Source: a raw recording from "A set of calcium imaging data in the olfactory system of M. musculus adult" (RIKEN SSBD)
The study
The collection holds in vivo two-photon GCaMP recordings from the mouse olfactory system (sensory neurons, their axon terminals in glomeruli, mitral/tufted cells), made to compare activity during nasal airflow (natural breathing, artificial sniffing or continuous flow) and during odors at several dilutions.

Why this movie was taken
It is one trial of a benzaldehyde/valeraldehyde series under periodic or continuous airflow; at least one other trial has the same caption. It shows mitral/tufted cells (dendrites in glomeruli, inferred) in a living adult mouse; GCaMP variant not recorded. Labels suggest benzaldehyde 1:100 and continuous airflow in place of sniff pulses; the odor itself may be pulsed. Odor onset, about 54 s, is inferred from other sampled trials or this one, not recorded; the end is unknown. Both panels show the same 509 x 24 µm strip, 0.66 µm per pixel. Top: fluorescence (gray), lightly smoothed. Bottom: dF/F against the mean of 47-52 s, 4 µm blur: black no change, red +30%, yellow +80%, white +150% or more, blue -25%, cyan -50%. 207 frames, 0.106 s apart, each the mean of 3 scans, cover 47.0-68.8 s of 76 s. No motion or bleaching correction; detector offset not subtracted.

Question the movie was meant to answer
Does fluorescence in this strip change around the presumed odor period under continuous airflow, and if so where, when and in which direction?

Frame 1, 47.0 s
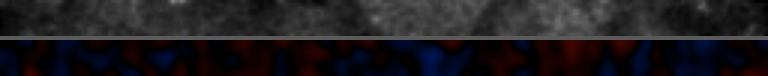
Mitral and tufted cells, the output neurons of the olfactory bulb, are at rest here, about 7 s before the presumed odor. Each normally sends one apical dendrite into a glomerulus, where it branches into a tuft and receives glutamate from sensory axons that share one odorant receptor. Periglomerular and short-axon cells shape that input, partly by inhibition, so an odor can excite some glomeruli and suppress others. GCaMP reports the calcium that enters dendrites through synaptic and voltage-gated channels, lagging and smoothing the electrical activity.

The strip probably crosses several glomeruli: two brighter territories, each roughly 75-85 µm wide, lie side by side with a darker gap between them, a size typical of mouse glomeruli. Their resting brightness reflects indicator level and tuft density as well as calcium, so it does not rank their activity.

In other work, sensory neurons also respond to airflow pressure, and sniffing imposes a rhythm on the bulb. Continuous flow should weaken that rhythm, letting the experiment ask what benzaldehyde alone does. For now, dF/F shows only weak, mixed-sign patches that do not follow the glomerular territories, more like noise than a coordinated response. This frame belongs to the baseline, so small deviations are expected.

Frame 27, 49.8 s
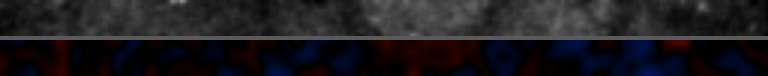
The mitral and tufted cells remain at rest, with no sustained response about 4 s before the presumed odor. The two bright glomeruli keep their borders and brightness, and dF/F stays weak everywhere.

The fluctuations are not always as patchy as in the first frame. The more central bright glomerulus swings most: it rises by about 10% as a whole at 47.2 s and dips to about -5% at 47.4 s. Its neighbour toward the dark end dips slightly with it then, is raised by about 5% at 49.2-49.3 s, and is back at baseline by 49.8 s. Each deviation fades or reverses within about half a second, so none counts as an event.

Some of this is probably real: mitral and tufted cells sharing a glomerulus are coupled by gap junctions and glutamate spillover in other work, so their spontaneous calcium can rise and fall together. Photon noise should be relatively smaller in a brighter tuft, not larger, but a slight focus shift could look the same. An odor response would have to be stronger, last longer and stay within a glomerulus.

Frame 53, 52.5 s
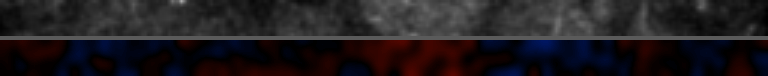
The mitral and tufted cells are still in their pre-odor state, but the more central bright glomerulus fluctuates as a unit. Its tuft falls to about -8% at 50.3-50.4 s and is low again at 50.7 s, rises by about 5% at 51.1-51.2 s and 51.5 s, is low at 52.1 s and is raised by about 6% at 52.5 s. The swings fill the glomerulus: its two halves move closely together, which pure photon noise would not do, so the shared-activity reading gains support.

Its neighbour toward the dark end swings less and independently. Single moments look opposite, such as 52.1 and 52.5 s, yet at 51.4 s both are raised, and over the whole resting period the two show essentially no correlation. The cells of each glomerulus therefore probably follow their own spontaneous input, and nothing here requires inhibition between the two. The swings keep no regular rhythm, so breathing is not an obvious pacemaker; slight focus shifts could still contribute. Because each swing reverses quickly, none is a sustained response.

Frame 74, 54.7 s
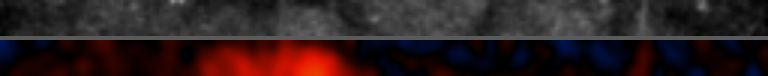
Mitral and tufted cells on the other side of the central bright glomerulus, away from the dark end, have abruptly become active. Their dendrites show no coherent rise at 54.4 s, yet by 54.7 s calcium is up about 20% on average, and nearly 40% at its strongest, across roughly 90 µm. The fluorescence itself brightens, most in a dim territory beside the central glomerulus. The activated zone could be one large glomerulus or two adjoining ones, since a weaker part flanks the peak.

The likely cause is odor-driven glutamate from sensory axons, depolarizing the tufts and opening calcium channels. The rise stops near the border of the central glomerulus, which stays near baseline, as expected if the two receive different receptor inputs. Tissue movement would hardly spare those brighter neighbours.

The neighbour toward the dark end was at most marginally raised at 53.2-54.0 s, and this faded. No clear suppression accompanies the response. Timing fits the presumed odor, though that onset may have been inferred from this very rise.

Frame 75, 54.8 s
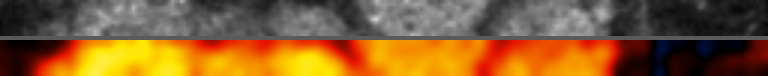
Mitral and tufted cells across most of the strip are now active: within about 0.1 s the response has grown from roughly 90 µm to about 370 µm. The territory farthest from the dark end, near baseline a moment ago, has jumped to about 75%, exceeding the first responder, which has itself reached about 60%. The central glomerulus and its neighbour toward the dark end have risen to about 60% and 50%, so they were not spared, only later.

Calcium rises less along the gaps between glomeruli, so each tuft is responding as a unit. The early zone now shows a stronger and a weaker part, favouring two adjoining glomeruli. A general brightness artifact should also lift the dark end, which stays near baseline, though the unsubtracted offset could hide a small response there.

A concentrated odor probably recruits many receptor types, with staggered latencies reflecting sensitivity or local circuitry; in other work onset latency is set largely by the glomerulus and varies over about 150 ms (PMC6397951). Spread of excitation between glomeruli, or a pressure change as the odor valve opens, could contribute.

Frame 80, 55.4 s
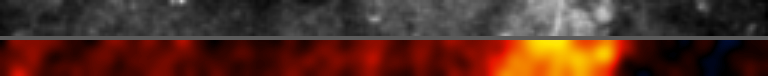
The mitral and tufted cells have fired a brief, staggered burst that is ending everywhere except in the bright glomerulus toward the dark end. The first responders fade first, falling from 54.9 s. The farthest territory and the central glomerulus peak near 95% at 54.9 s, hold 80-90% at 55.0 s, then drop to about 10-15% by 55.4 s. The neighbour toward the dark end averages about 130-140% at 54.9-55.1 s, with parts at 150% or more, and is still nearly 60% up. A thin process, probably a dendrite, and round bodies at its edge, perhaps tufted cell somata, brighten with it.

The dark end joins late: it rises about 25%, and about 45% beside the bright glomerulus, around 55.1 s and returns to near baseline. Scattered light alone fits poorly, since its neighbour was already near peak at 54.9 s.

Different latencies and durations suggest distinct receptor inputs. A short odor pulse, inhibition by periglomerular cells, or a breath-like drive could end the burst so quickly; this single cycle cannot separate them.

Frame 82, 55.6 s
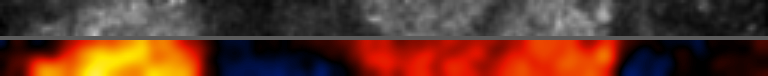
Mitral and tufted cells have begun a second burst, with a different leading glomerulus. By 55.5 s the first burst had drained away outside the bright glomerulus toward the dark end, and the central glomerulus was slightly below baseline. One frame later, calcium in the farthest territory has jumped to about 60%, and above 80% in parts, across roughly 90-110 µm, while the central glomerulus has reached only about 25%. Their bright neighbour stops decaying and turns up slightly, from about 32% to 37%, so new input is already offsetting its decline.

The territory that led the first burst stays at or slightly below baseline between these active zones, so the order is not fixed. It may yet respond late, or inhibition or adaptation may be holding it down; the dip is too small to decide.

The farthest territory reactivates about 0.8 s after its first jump, which weakens the idea of one short odor pulse. Repeated drive fits better, from residual breathing or pulsed odor or flow, although two bursts do not establish a rhythm.

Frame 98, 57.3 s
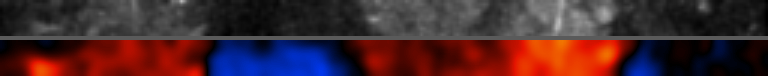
Mitral and tufted cells now follow a regular drive while one glomerular territory is becoming suppressed. Calcium in the three excited territories peaks near 55.7, 56.3 and 56.9 s, about 0.6 s apart, falling sharply between. Peaks are about 120-130% in the farthest territory, 85-95% in the central glomerulus and 115-135% in its bright neighbour toward the dark end, so the response neither fades nor clearly grows. The dark end follows weakly, by about 20%. No such rhythm ran before the response. In a second trial with the same label it has the same period and starts with that trial's own, slightly earlier onset. Onset-locked pacing fits pulsed odor or flow better than breathing, though neither was recorded.

The farthest territory already climbs at 56.1 s and, more clearly, at 56.7 s, while the central glomerulus has barely begun to rise, so it runs at an earlier phase. It falls to about 17% by 57.3 s.

The first burst's leader declines from near baseline to about -15%, barely recovering while its neighbours peak. The dip noted earlier is therefore a sustained suppression. Inhibition recruited by active glomeruli, or loss of tonic input, probably lowers its resting calcium; a general signal loss would not spare its neighbours.

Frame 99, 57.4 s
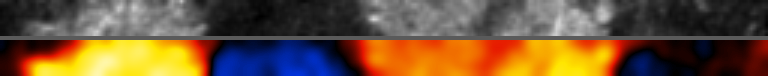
The mitral and tufted cells of all three excited territories have started another cycle almost together. Within one frame, calcium in the farthest territory jumps from about 17% to 90%, the central glomerulus climbs from about 12% to 50%, and its bright neighbour toward the dark end rises from about 36% to 64%. The raw fluorescence brightens over the same tufts. Such a fast, shared onset suggests a synchronous volley of sensory glutamate, arriving about 0.6 s after the previous onset, which strengthens the case for a paced drive.

The farthest territory makes the largest jump, so it probably gets stronger or slightly earlier input. Its half-rise falls about 0.04-0.06 s ahead of the other two, less than one frame, but in the same order as in the cycles just before.

The suppressed territory stays near -15%, sharply bordered by active dendrites on both sides. It neither joins this volley nor visibly deepens with it, which fits slow or tonic inhibition, or lost input, better than a brief inhibitory pulse per cycle. Slow GCaMP decay could, however, hide such pulses.

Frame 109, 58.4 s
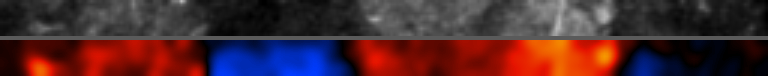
The mitral and tufted cells complete two more cycles, peaking near 57.5 and 58.1 s and emptying by 57.9 and 58.4 s, so the 0.6 s rhythm has now persisted since about 55.7 s. The bright glomerulus toward the dark end averages about 130% at its peaks and keeps 33-38% at troughs, whereas the central glomerulus falls to about 14-17%. The farthest territory peaks and drops slightly ahead of both, although a small structure at its outer edge, perhaps a soma or dendrite, decays more slowly and still holds about 50% locally.

The dark end again follows weakly, rising about 20% at both peaks. Its rise reaches far from the bright glomerulus almost evenly, so nearby scatter alone fits poorly. The part beside that glomerulus, around a thin process, dips slightly below baseline in troughs, perhaps from weak inhibition.

The suppressed territory stays near -15%, slightly shallower at its neighbours' peaks and deepest at 58.4 s. That ripple is smallest in its middle and larger toward the active tufts, as spilled light would make it, so sustained inhibition or lost tonic input remains likely.

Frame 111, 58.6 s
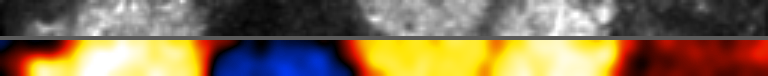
The mitral and tufted cells of the excited territories fire the next volley on schedule, about 0.6 s after the last one began, and their order is clearly visible. In the farthest territory, calcium climbs from about 18% to 50% by 58.5 s, while the central glomerulus has barely begun to rise (about 25%) and its bright neighbour is almost unchanged. One frame later all three have surged, to about 120%, 90% and 115-120% respectively. This supports the small lead suspected at 57.4 s. Stronger sensory input, reaching threshold sooner in each cycle, probably explains it, although a different receptor latency or local circuit timing would look similar; in other work onset latency is glomerulus-specific (PMC6397951).

The dark end joins only at 58.6 s, by about 15-20%, as a weak, late follower.

The suppressed territory stays near -10 to -17%. Only its edges, next to the active tufts, move toward or above baseline, as light spilling from them would produce, so its own cells show no clear volley.

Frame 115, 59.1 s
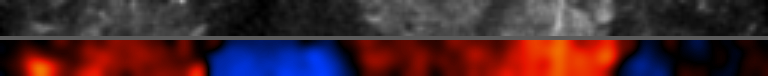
The mitral and tufted cells are emptying after the volley, and the early glomerulus also turns off first. The farthest territory peaks at 58.6 s, whereas the bright glomerulus toward the dark end peaks at about 130% one frame later. By 59.1 s the farthest and central tufts are down to about 12-15%, while the bright one keeps about 34%. Longer firing or slower calcium clearance could explain that.

The small structure at the farthest territory's outer edge and the bright glomerulus's thin process remain near 45-55%. Thicker dendrites or somata clear calcium slowly, so this fits the earlier guess.

The dark end rises about 20% at 58.7 s, then dips about 7%, and up to 13% locally, below baseline beside the bright glomerulus, the same place as in earlier troughs, supporting weak local inhibition. The suppressed territory deepens slightly to about -16% as neighbouring light fades.

No new volley has begun, and none is due yet: only about 0.5 s has passed since the last one began, so this trough belongs to the regular rhythm.

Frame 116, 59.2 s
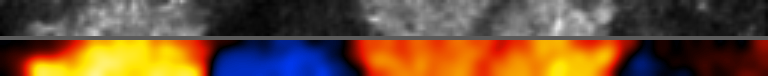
The mitral and tufted cells of the three excited territories fire the next volley within this one frame. Calcium in the farthest territory jumps from about 15% to 80%, the central glomerulus rises from about 12% to 50%, and its bright neighbour climbs from about 34% to 60%. The farthest territory again makes the largest step, as at 57.4 s, which fits stronger or slightly earlier sensory input.

This onset follows the last by about 0.6 s, like those before it. The step falls in a slightly different place in the cycle from one volley to the next only because 0.1 s frames do not divide the interval evenly. All three territories keep the same beat, so they share one paced drive. Such even timing fits pulsed odor or flow better than breathing, which usually varies, although neither was recorded.

The suppressed territory stays near -15%, so even this synchronous volley does not recruit it. Beside the bright glomerulus, the dark end's dip shrinks slightly, possibly from scattered light.

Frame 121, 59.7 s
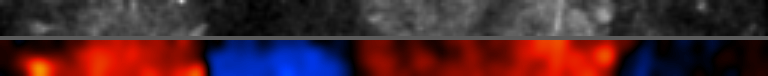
The mitral and tufted cells complete the volley and empty again, with a fast rise and a slower, staggered fall. All three excited territories peak at 59.3 s: the farthest at about 120%, the central one at 95%, the bright glomerulus toward the dark end at 130%. The farthest is already down to 90% at 59.4 s while the other two stay closer to their peaks. By 59.6 s they keep about 26%, 25% and 49%; one frame later the central and bright tufts are still falling, to about 12% and 27%, while the farthest has stopped falling, at about 25%. The bright glomerulus's distinctive feature is thus the larger calcium it retains, probably from prolonged firing or slower clearance.

The dark end reaches about 20% one frame after the volley begins, then falls to baseline or slightly below. The small dip lies beside the bright glomerulus, which would fit weak inhibition following excitation, though it is close to noise.

The suppressed territory stays near -13 to -16% throughout, so its suppression outlasts individual volleys.

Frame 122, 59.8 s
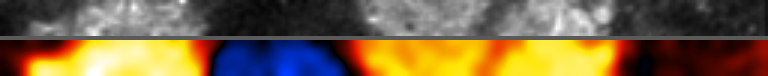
The mitral and tufted cells of all three excited territories fire another full volley within one frame. Calcium jumps from about 25% to 108% in the farthest territory, from 12% to 70% in the central glomerulus, and from 27% to 87% in its bright neighbour. The larger steps than at 59.2 s need not mean stronger drive, because this frame simply catches the volley later in its rise.

Onset again comes about 0.6 s after the last, so the rhythm continues without drift. A fixed-interval pulse of odor or flow fits this better than free breathing, within 0.1 s sampling.

The dark end has risen by about 8% in this same frame, most far from the bright glomerulus, while the adjoining part stays near baseline, favouring a separate weak responder over scattered light. The suppressed territory holds near -13%, again unrecruited.

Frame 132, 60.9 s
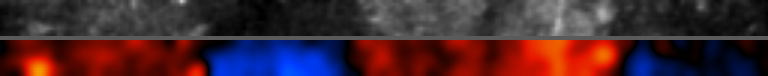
The mitral and tufted cells empty one volley, fire another and empty again, and the farthest territory once more leads. It falls to about 19% by 60.2 s, then climbs to about 46% at 60.3 s while the central glomerulus has barely begun to rise, to about 23%, and its bright neighbour is still declining, to about 31%. By 60.5 s all three are at or near their peaks, about 100-120%, 88% and 122%. This repeats the lead seen at 58.6 s, so stronger or faster sensory input to that glomerulus looks consistent. The interval is again about 0.6 s, so the rhythm is unchanged.

The dark end rises about 20% at 60.5 s, then by 60.9 s dips 5-10% below baseline beside the bright glomerulus and only marginally farther out. Excitation followed by a dip has now recurred enough to strengthen the case for weak, delayed inhibition, although focus shifts could contribute.

The suppressed territory reaches about -17 to -20% at 60.9 s, its suppression still undiminished.

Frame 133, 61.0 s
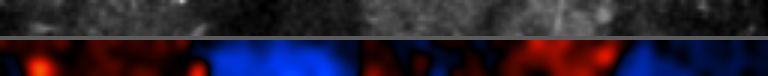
The mitral and tufted cells keep emptying, and this trough is deeper than any since the rhythm settled. Within one frame the central glomerulus falls from about 13% to a mixture around baseline, the farthest territory from about 14% to 5%, and the bright glomerulus from about 31% to 13%. Earlier troughs stopped higher, because the next volley arrived before calcium had cleared. About 0.6 s after the last onset another volley should just be starting, first in the farthest territory, yet that territory is still falling. In so regular a rhythm this suggests that the drive has stopped, perhaps because the odor ended, though a single missing rise cannot prove it.

The slow structures stand out as the tufts clear: the spot at the farthest territory's outer edge stays near 45%, as expected of a thick dendrite or soma.

The dark end's dip now spreads farther out, about 10% below baseline beside the bright glomerulus and 5% beyond, favouring delayed inhibition or lost tonic input there. A slight focus shift could contribute, although the suppressed territory, about -18%, barely changes.

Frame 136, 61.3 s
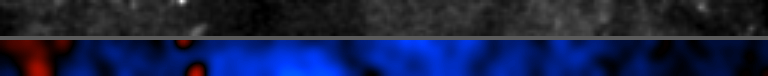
The mitral and tufted cells have stopped firing volleys, and all three excited glomeruli now empty past their resting calcium. The central tuft falls below baseline at 61.1 s and reaches about -18% by 61.3 s. The farthest territory settles near -7%, and the bright glomerulus crosses baseline by 61.2 s, ending near -11%. Clearance alone should stop near baseline, so tonic activity has probably been reduced, by inhibition, afterhyperpolarization or weaker sensory input.

About 0.8 s after the last peak, the next volley is overdue. After so regular a train, the odor or its pulsing has probably ended; a breathing pause is less likely.

The suppressed territory barely changes, at about -20%, while the dark end's dip becomes shallower. That difference, and the persistent rise in the small structures at the farthest territory's two edges, argue against uniform signal loss. Bleaching would be too slow for this fall, though a focus shift could contribute.

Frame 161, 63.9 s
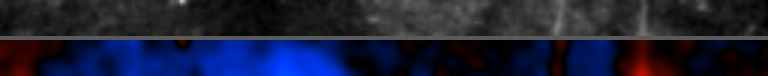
The mitral and tufted cells remain without volleys, and the excited glomeruli recover from their undershoot at different speeds. The central tuft sinks further, to about -24% at 61.6-62.0 s, then climbs slowly to near baseline by 63.9 s. Its bright neighbour, shallower at about -16%, has recovered about half by 62.7 s, though part still sits near -10%. A second or more of undershoot and gradual return fits fading inhibition or afterhyperpolarization, or sensory input recovering from adaptation.

More than 3 s without a volley, after a train that never missed a beat, makes the end of odor delivery the likely reason.

The farthest territory stays near -10 to -14%, and the first burst's leader near -16 to -21%, so its suppression outlasts the volleys that might have driven it.

Two thin processes behave separately from the tufts: one in the dark end rises from about 62.1 s, the other, in the bright glomerulus, from about 63.1 s. They probably are dendrites of individually active cells: the tissue does not shift sideways measurably, and both brighten after the volleys in a second trial too. A focus shift could still sharpen them.

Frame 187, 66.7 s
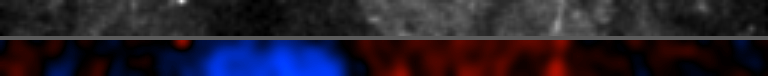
Most mitral and tufted cells have returned to their resting state, leaving one suppressed territory on its own. Calcium in the farthest territory climbs gradually from about -10% to around baseline by 66.3-66.7 s, later than in the central tuft, so recovery time differs between glomeruli. The first burst's leader stays near -17 to -20% across roughly 95 µm, now with distinct borders and two lobes, supporting the two-glomerulus reading. Suppression lasting over 5 s after the volleys suggests persistent inhibition, lost tonic input or adaptation; local bleaching or lasting displacement is not fully excluded.

The bright glomerulus sits about 5% above baseline much of the time from 64.8 s, and at 66.7 s the central tuft joins it, at about 7%. The central rise resembles the pre-odor fluctuations, probably returning spontaneous activity, not a new volley.

The two thin processes stay brighter than before the odor, the one in the dark end weakening after about 66 s. They flicker without a consistent relation to each other, and the tissue shows no measurable sideways shift, so individually active dendrites remain plausible, with focus drift as the alternative.

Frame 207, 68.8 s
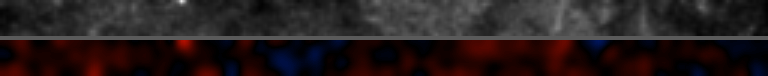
The mitral and tufted cells of the last suppressed territory, the first burst's leader, are released from suppression. Its calcium holds near -16 to -20% until about 67.8 s, then climbs at an increasing rate over about one second, to around baseline at 68.8 s. The fluorescence itself brightens there. The lobe beside the farthest territory is slightly ahead, reaching half recovery near 68.4 s, about 0.1 s before the lobe beside the central glomerulus, so the two, if they are separate glomeruli, share the release without being exactly synchronous.

Suppression therefore lasted more than 12 s, about 7-8 s beyond the last volley, and its end was faster than the gradual recovery of its neighbours. Tonic firing probably resumed as inhibition fell below a threshold or sensory input returned. A second trial with the same label shows the same recovery at almost the same time, so a chance spontaneous restart is unlikely; a process of fixed duration, or an unrecorded change in flow, could set it.

This reversal argues against the bleaching I left open, and neighbours changed too little for a general focus shift. They show only weak fluctuations, with no new volley. Recording ends here, so whether the recovery lasts is unknown.

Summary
Mitral and tufted cells receive glutamate from sensory axons in their glomeruli, while local inhibitory circuits shape their output; GCaMP reports the resulting dendritic calcium. At rest (47.0-54.4 s), they showed only weak, brief fluctuations, mainly in the central glomerulus, with no regular rhythm. At 54.7 s, one territory, probably two glomeruli, responded first; by 54.8 s most of the strip had joined. The cells then diverged. Three territories (the farthest, the central and the bright one toward the dark end) fired ten volleys until about 60.5 s. The second followed the first by about 0.8 s; the rest came at a steady 0.6 s. Their peaks averaged about 85-140%, with little adaptation. The dark end followed weakly, by about 20%. The first responder instead fell to about -15% by 57.3 s and -20% by 61.3 s, and skipped every later volley. After the volleys stopped, the excited glomeruli sank below baseline (61.3 s). The central tuft recovered by about 64 s and the farthest by about 66.4 s. The first responder stayed suppressed until about 67.8 s, then returned to around baseline by 68.8 s.

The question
Partly answered. Fluorescence clearly changes, in both directions and by glomerulus: compare 47.0 s with 54.7-54.8 s (onset), 58.6 s (three territories excited beside a suppressed one), 60.9 s (suppression persisting in a trough) and 61.3 s (undershoot). Sharp borders, opposite signs in neighbours, near-complete return by 68.8 s and absence of measurable sideways shift argue against bleaching or general brightness change; focus shifts may still affect small signals. A second trial with the same label repeats the pattern. Percentages are approximate, and probably too small, because the detector offset remains. The cause is less certain: odor onset is inferred, perhaps from this rise, its end is unknown, and breathing or pulsed delivery was not recorded. Attribution to benzaldehyde needs blank-air trials; in a valeraldehyde trial under continuous airflow the same territories respond in a different pattern, which already points to odor identity.

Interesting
1. The first responder became the suppressed territory, and its suppression outlasted the last volley by 7-8 s, then lifted over about a second, at nearly the same time in a second trial. Early excitation may recruit lasting inhibition, or its sensory input may adapt. The sequence is clear; the mechanism is a guess. Test: image sensory terminals and mitral/tufted dendrites together, vary odor duration, and block GABA receptors locally.

2. Volleys ran at a steady 0.6 s despite continuous airflow, only during the response, and with a phase locked to its onset in two trials. The same period paces the artificial-sniff trials, there already before the odor. Pulsed odor or flow is therefore more likely than breathing, though unrecorded. Test: record breathing, flow and valve signals, and change the pulse interval.

3. The farthest territory led the other two in these regular volleys, by roughly 0.02-0.06 s (plain to see at 58.5 and 60.3 s), whereas the bright glomerulus retained more calcium between them. Input strength, receptor latency and calcium clearance may differ between them. Confidence is fair for the lead, which recurs although it is shorter than one frame, and low for the cause. Test: faster imaging across dilutions, with electrical recording of spikes.

